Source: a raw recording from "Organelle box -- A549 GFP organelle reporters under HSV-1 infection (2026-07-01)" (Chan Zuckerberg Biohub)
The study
Live A549 human lung adenocarcinoma cells, each well carrying one GFP-tagged organelle marker, are filmed uninfected or with mCherry-tagged herpes simplex virus 1 (HSV-1) at MOI 3, on a spinning-disk confocal.

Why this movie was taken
It is one of 16 infected fields (well B5) with GFP-tagged G3BP1, a stress granule marker; 9 uninfected fields (well A5) are the control. The collection pairs organelle reporters with infection; this field was not chosen for what it shows. Top left: G3BP1-GFP, the archive's maximum projection, which may not span the cells' whole depth. Top right: label-free phase, one plane. Bottom left: viral mCherry, which fills infected cells, one plane. Bottom right: Hoechst (DNA), one plane. 0.351 µm per pixel. Seven frames, at 0, 3, 6, 9, 12, 15 and 18 h after virus was added; cells can move, divide or detach unseen between frames. Contrast is fixed, gamma is 0.7, and the brightest parts can saturate. Bleaching, drift and focus are uncorrected. Fields of one well may overlap and are not independent replicates.

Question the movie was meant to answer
Do G3BP1 distribution, cell shape, nuclear DNA staining and viral mCherry change over 18 h after virus is added, and if so when and in which cells?

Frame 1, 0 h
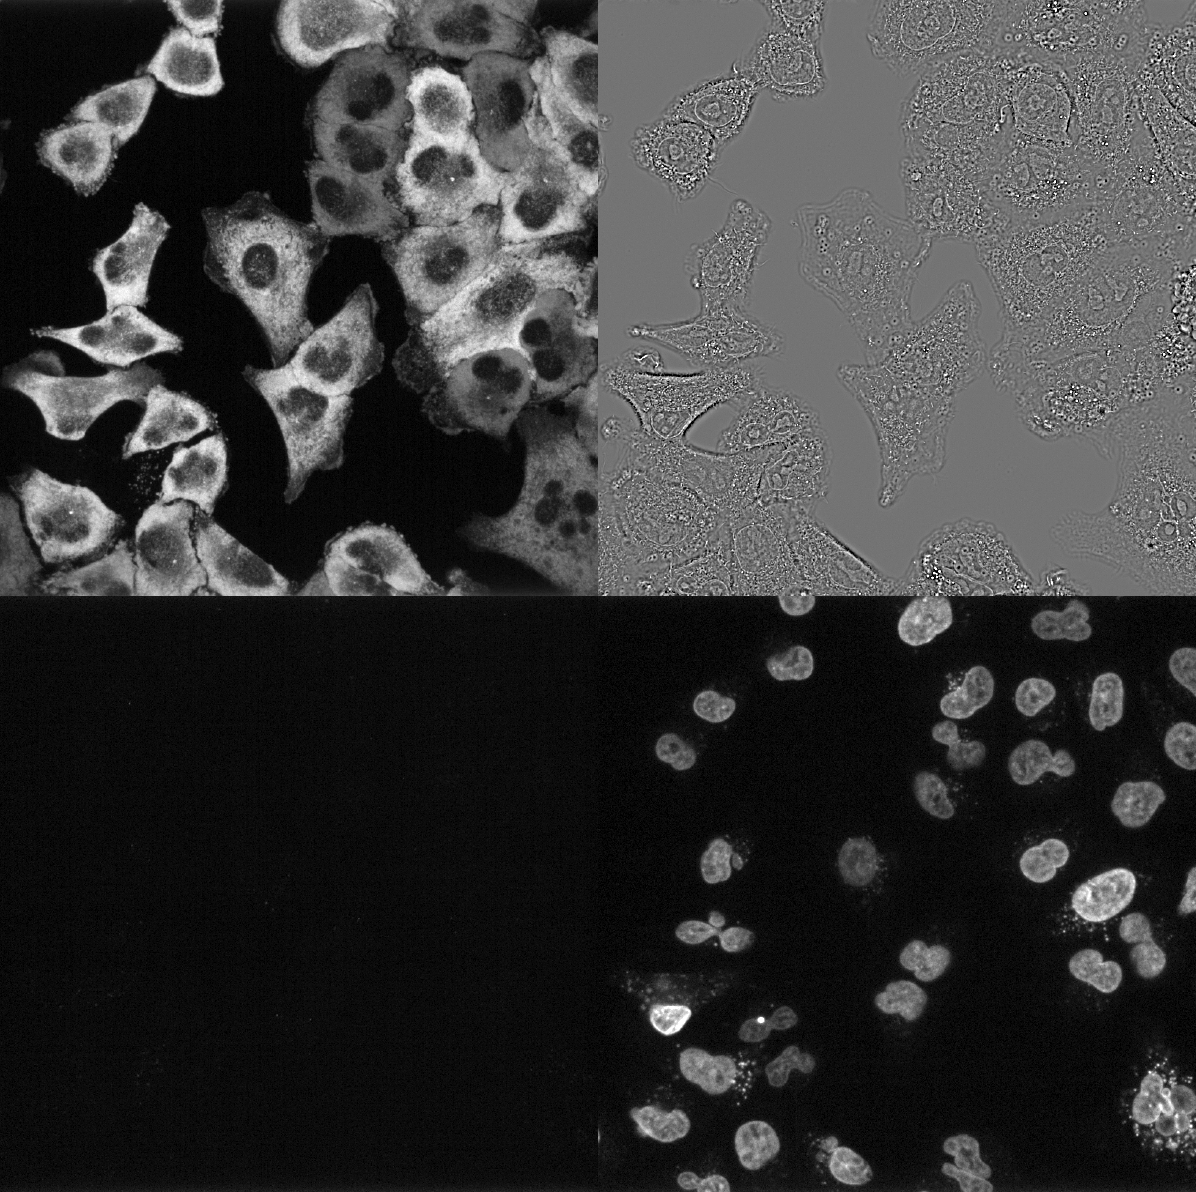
These A549 lung epithelial cells are at the start of infection, with no viral gene expression detectable yet: viral mCherry is essentially absent, as expected before incoming genomes can reach nuclei and be transcribed. G3BP1 is an RNA-binding protein that normally stays dispersed in the cytoplasm. When translation initiation stalls, for example after PKR senses double-stranded RNA and phosphorylates eIF2α, G3BP1 binds the released mRNA and condenses with it into stress granules. In other studies, HSV-1 counters this response with ICP34.5, Us11 and the RNase vhs, so granules may be scarce even in productive infection. The virus copies its DNA in the nucleus, where expanding replication compartments typically push host chromatin aside.

Here G3BP1-GFP fills the cytoplasm diffusely and is low in nuclei, so most cells show no sign of a stress granule response. A few have an isolated bright spot, too few to suggest one. Expression differs between neighbours, so each cell is best compared with itself. The cells are spread and adherent, some with thin lamellae. Many nuclei are lobed or fragmented, and one is compact and bright, so these irregularities precede any viral effect. Hoechst-positive specks around some nuclei are probably dye held in lysosomes, though cytoplasmic DNA is possible.

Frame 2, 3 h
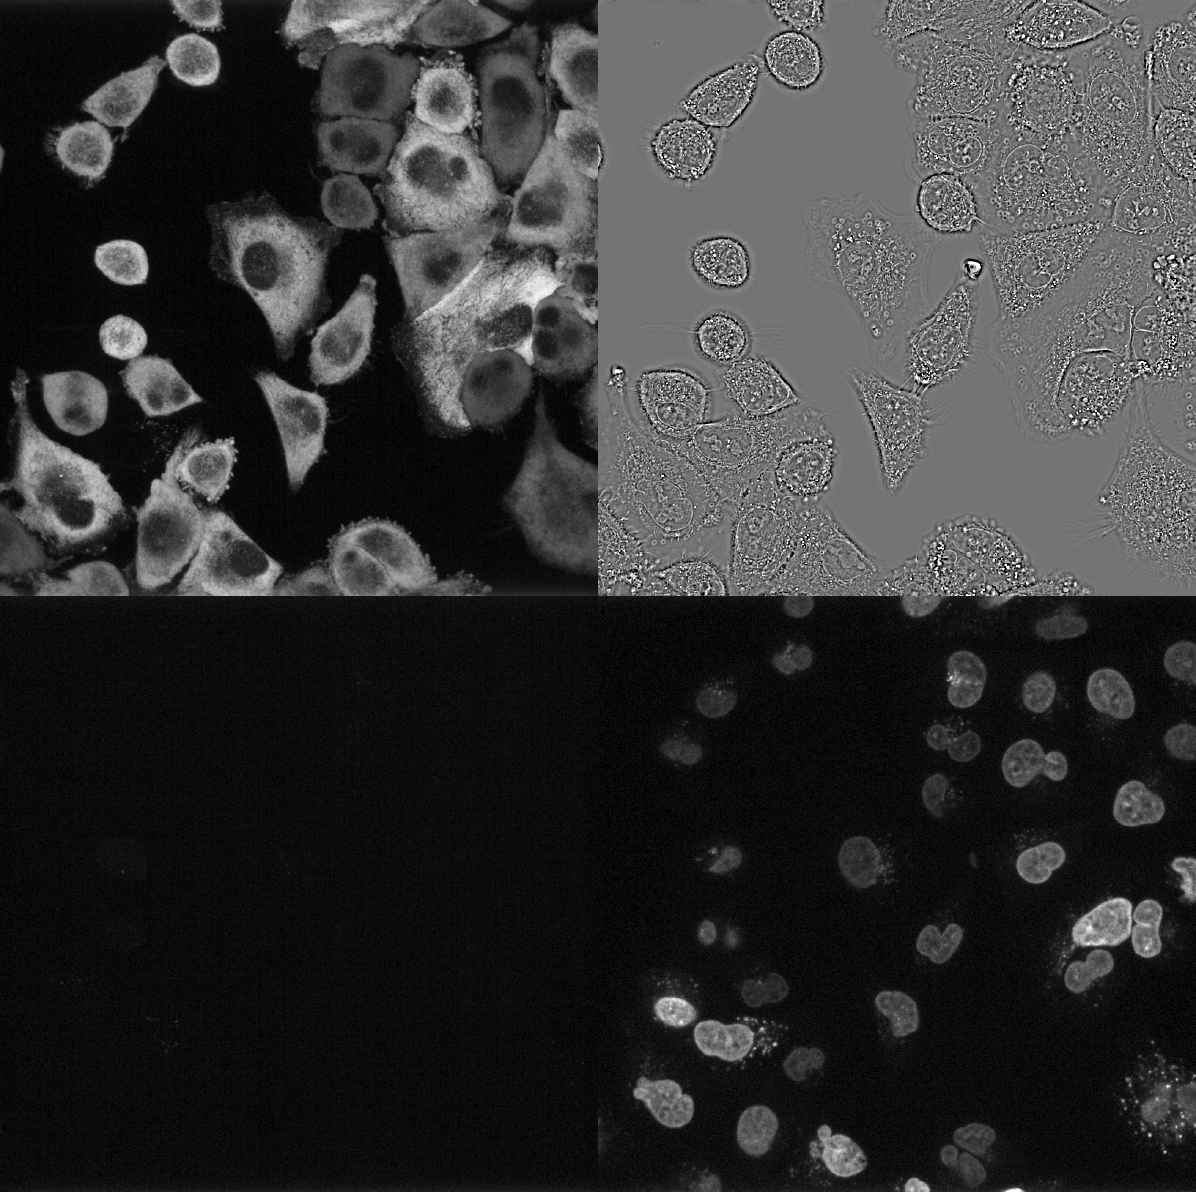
The cells at the colony edge and the isolated ones are losing adhesion and contracting, while the large flat cells and much of the crowded group stay spread. Two neighbours on the sparse side went from angular to small and round, and other cells pulled in their lamellae, leaving thin retraction fibres, so the area covered by cells fell by about a tenth. Uninfected cells in the control well instead spread further over these three hours, so this is probably early cytopathic effect, as in other studies where HSV-1 remodels actin within hours; a response to adding the inoculum itself is not excluded. Mitosis is unlikely to explain such widespread rounding, as no condensed chromosomes show.

Viral mCherry is still almost absent. A diffuse trace fills those two rounded cells and is probably the first viral expression: uninfected cells never rise above background, and bleed-through would also light other cells with as much G3BP1-GFP.

G3BP1 stays diffuse, so the rounding comes without a visible stress granule response. Its weaker nuclear exclusion in round cells probably reflects cytoplasm projected over the nucleus. Hoechst dims by a quarter or more even in cells that stay flat, faster than in uninfected nuclei, so nuclei lifting from the single plane cannot be the whole explanation; changed chromatin or dye uptake may contribute.

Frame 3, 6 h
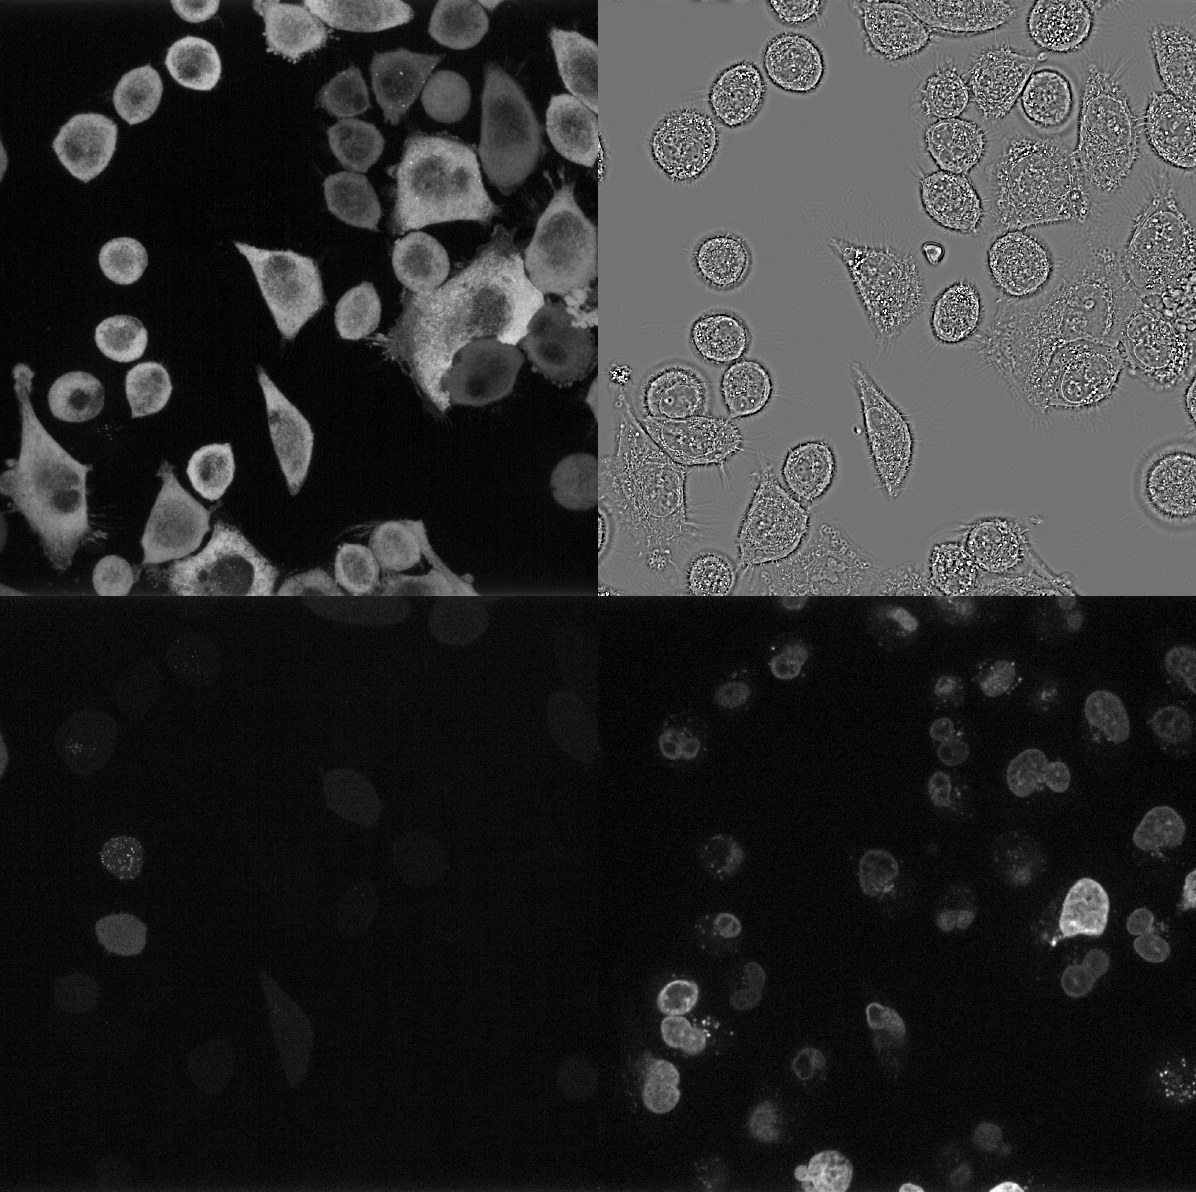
Viral gene expression is now under way in many cells. The two cells that rounded first are among the strongest for mCherry, so their 3 h trace was real expression. One is filled evenly; the other also has bright dots, inside it and along its margin, perhaps viral protein assemblies or lysosomes. Fainter signal appears in other contracted cells, including the spindle-shaped one, while the broad, flat cells still lack it.

The main contraction falls in this interval: it has spread into the crowded group, opening gaps between former neighbours, the large cell at its lower edge is now a ball, and the area covered by cells is down by a further quarter. Uninfected cells are still spreading at this time, so infection is the likely cause, although rounding often precedes detectable mCherry.

Several mCherry-positive cells, including the spindle-shaped one, now have nuclei with a Hoechst rim around a dim centre. Replication compartments are probably pushing chromatin outward, though a changed focal plane could contribute.

G3BP1 remains diffuse apart from a few tiny specks in two cells of the group. Infected cells therefore show no clear stress granule response, consistent with viral suppression or with no trigger yet.

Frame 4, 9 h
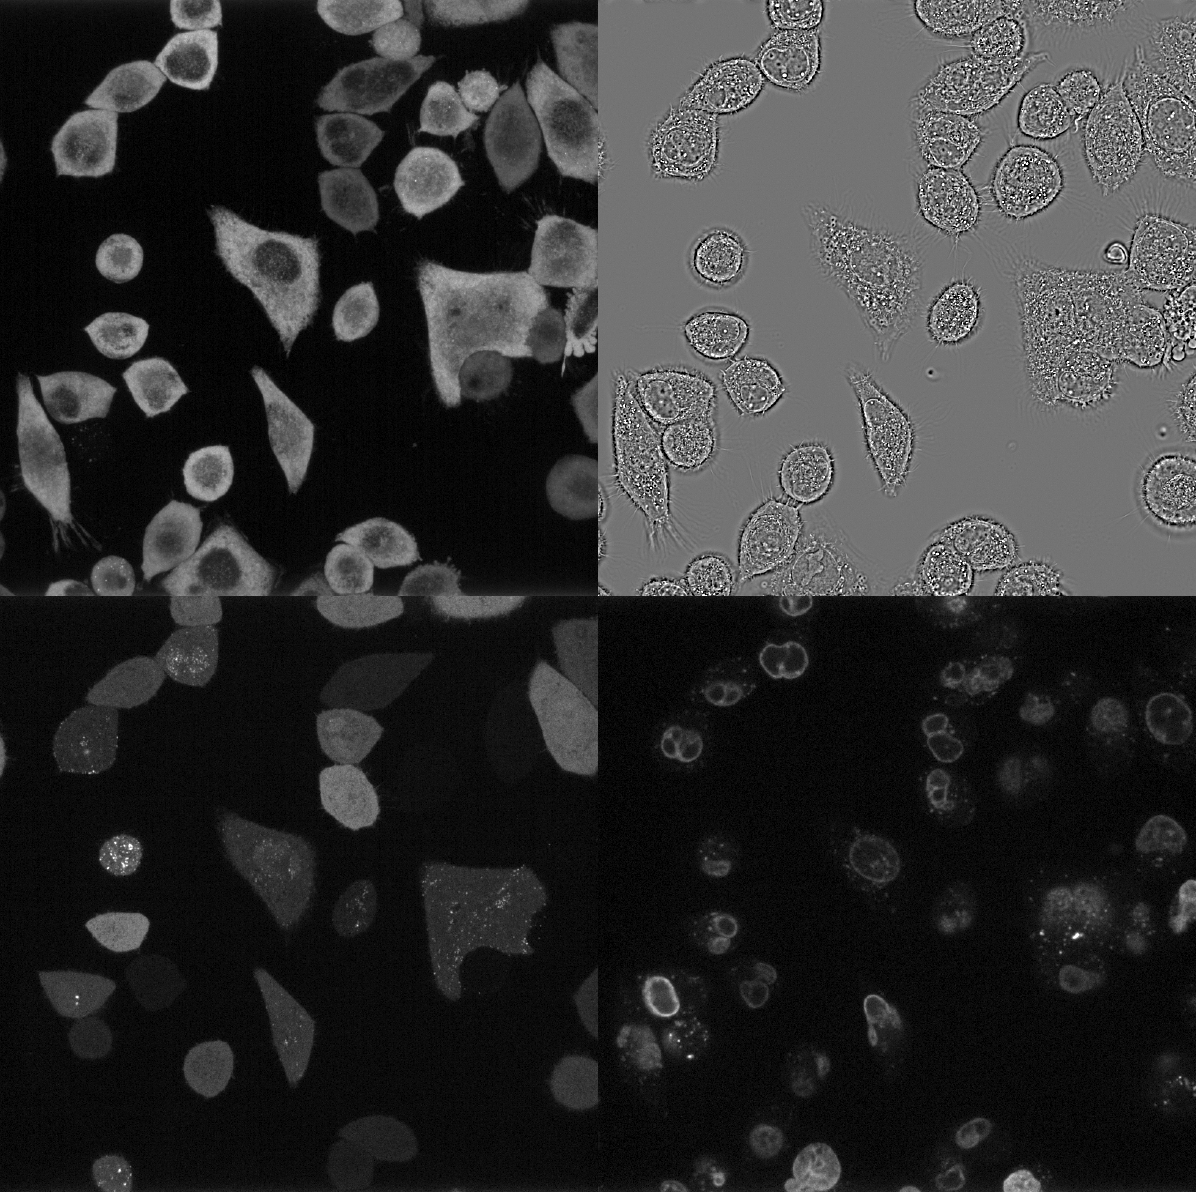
Most cells now express the viral reporter, with mCherry rising from faint to clear in nearly all of the chain of cells at the sparse edge and in much of the crowded group. Signal above the uninfected range now covers about 70% of the cell area, against under 20% at 6 h. A few, such as an elongated cell in that group, stay nearly negative, perhaps because infection began later or failed. mCherry also dots several cells, and in the lowest chain cell dots now line the margin, which could be viral assemblies at the surface; the internal dots could also be lysosomes.

Chromatin displacement is spreading with expression: more mCherry-positive nuclei, including the central spread cell's, have Hoechst rims around dim interiors, as expected of replication compartments expanding at this stage (PMC6832731), while the elongated near-negative cell's nucleus lacks one.

Several contracted cells have partly respread, and a large flat cell is now positive, so early rounding was partly reversible and not needed for expression. The field as a whole stays contracted while uninfected cells keep filling theirs, so the contraction itself still looks like a virus effect.

G3BP1 remains diffuse, its nuclear exclusion sharper in the respread central cell. One round cell at the lower edge holds several small G3BP1 specks and a few mCherry dots; these may be small granules or autofluorescence. Most expressing cells show no clear stress granule response.

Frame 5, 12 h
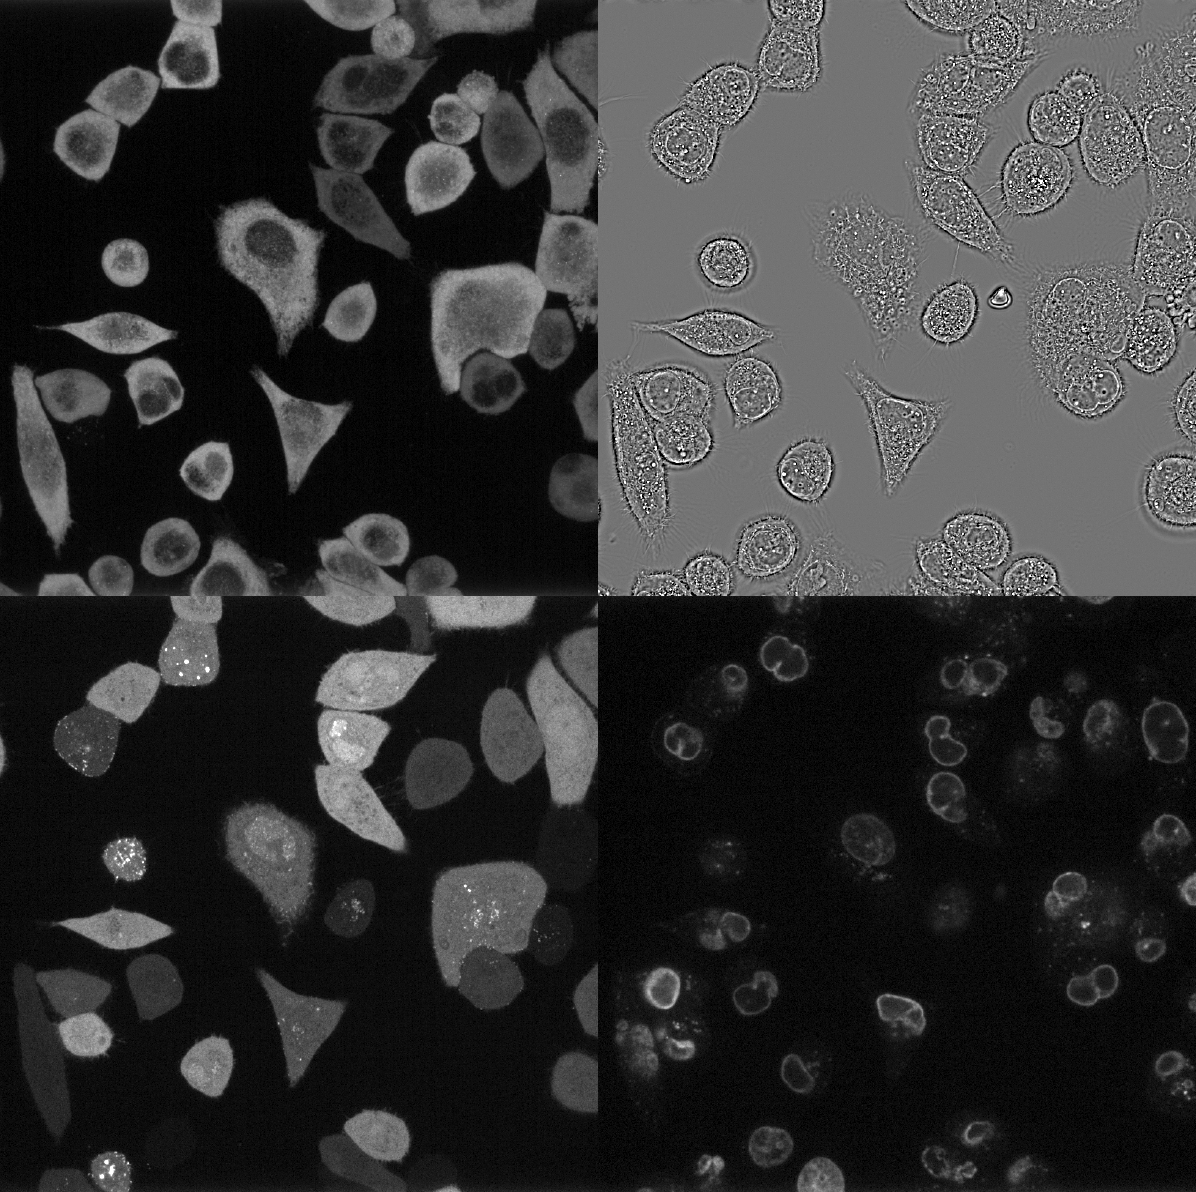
Infection has reached nearly every cell, and viral expression is climbing fastest in the crowded group. Two cells there that were almost negative at 9 h, one oval and one round, are now clearly positive, so their infection was probably late rather than failed. A small round cell at the sparse edge has also brightened sharply, while a few neighbours stay dim.

The reporter now concentrates in the nuclei of some strong expressers, with bright patches in one group cell and speckles in the central spread cell. These may be replication compartments, though the marker's fusion partner is unknown. Chromatin rims have sharpened in many nuclei, but the oval cell's nucleus remains mottled, fitting its later start.

In one chain cell, many small mCherry dots have given way to fewer, larger ones without G3BP1 counterparts, arguing against stress granules. G3BP1 stays diffuse, with clearer nuclear exclusion, perhaps because swollen nuclei leave less overlying cytoplasm.

Several positive cells are extending new processes, so productive infection still permits respreading.

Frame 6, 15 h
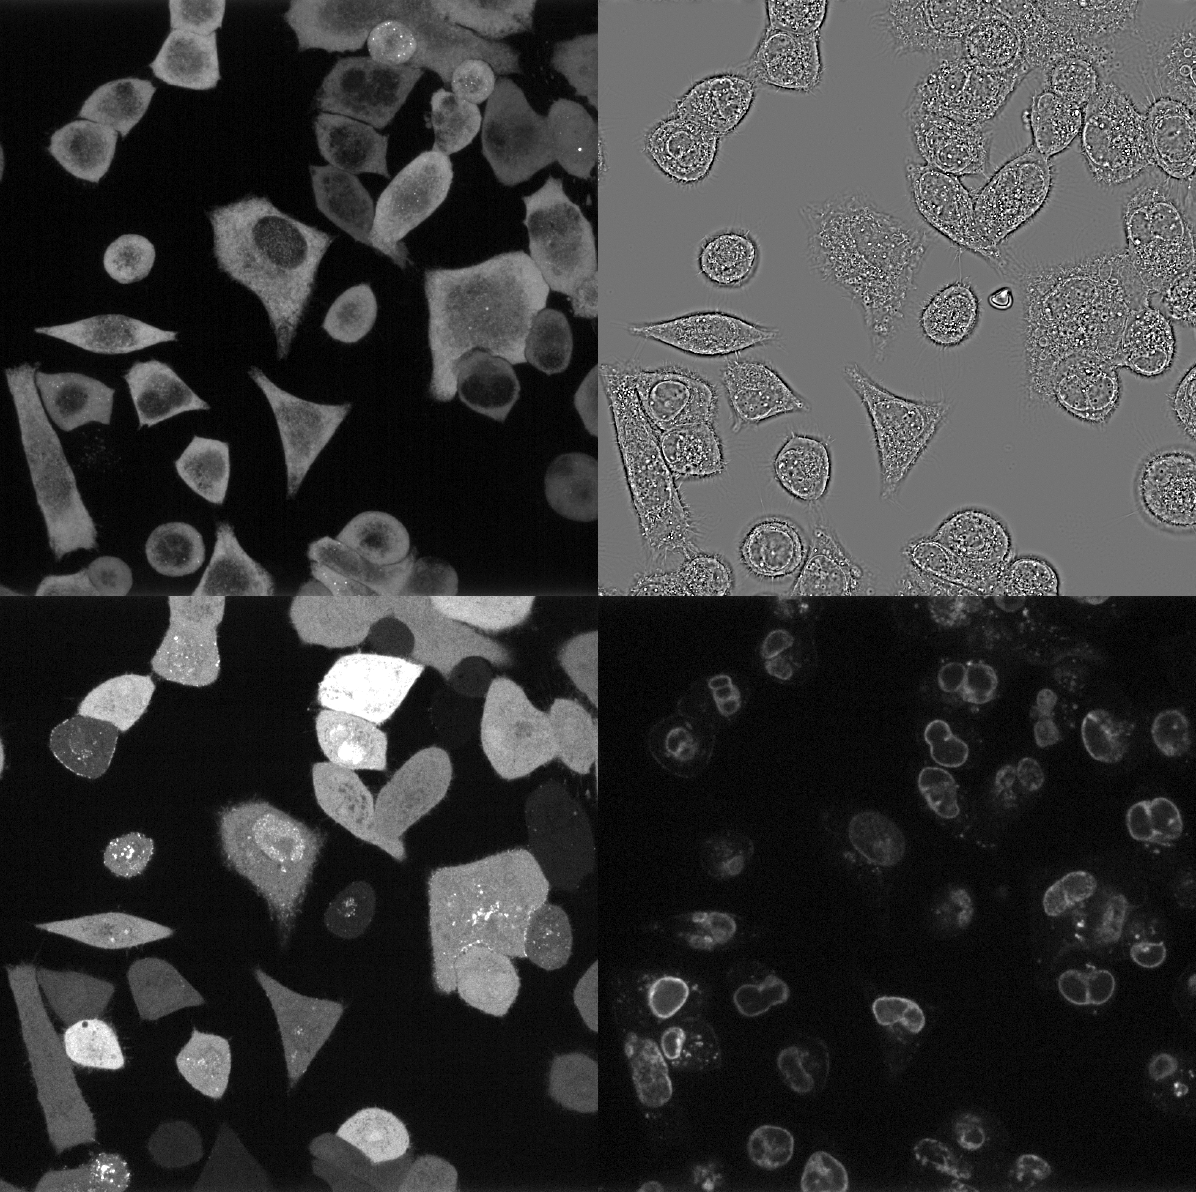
Infected cells are still building up viral protein, but unevenly. The uppermost strong expresser in the crowded group has brightened to saturation, and its neighbour's nuclear patches have grown, while the round cell beneath the large flat cell and the elongated sparse-side cell have risen from faint to clear. The late-starting oval cell now has a Hoechst rim, so chromatin displacement is probably following its expression.

mCherry dots now line the large cell's contacts with its neighbours more clearly, but they also persist along the lowest chain cell's margin, where they were present at 9 h, and around the isolated round cell, which touches no neighbour. This suggests surface-associated virus in general more than sorting to junctions, though lysosomes or adherent particles remain possible. The upper chain cell again has many small dots, so the apparent coalescence at 12 h may have been a focal-plane difference.

G3BP1 has formed several bright specks in a round cell at the top whose mCherry is only now appearing, and a few in a cell at the lower edge. These may be stress granules: in two other infected fields of this well, some weakly expressing cells hold clear clusters of G3BP1 granules by this time, while two uninfected fields have none. Viral suppression may be weak in such cells, or translation arrest may be what keeps their reporter low. Strong expressers stay diffuse, and several continue to spread.

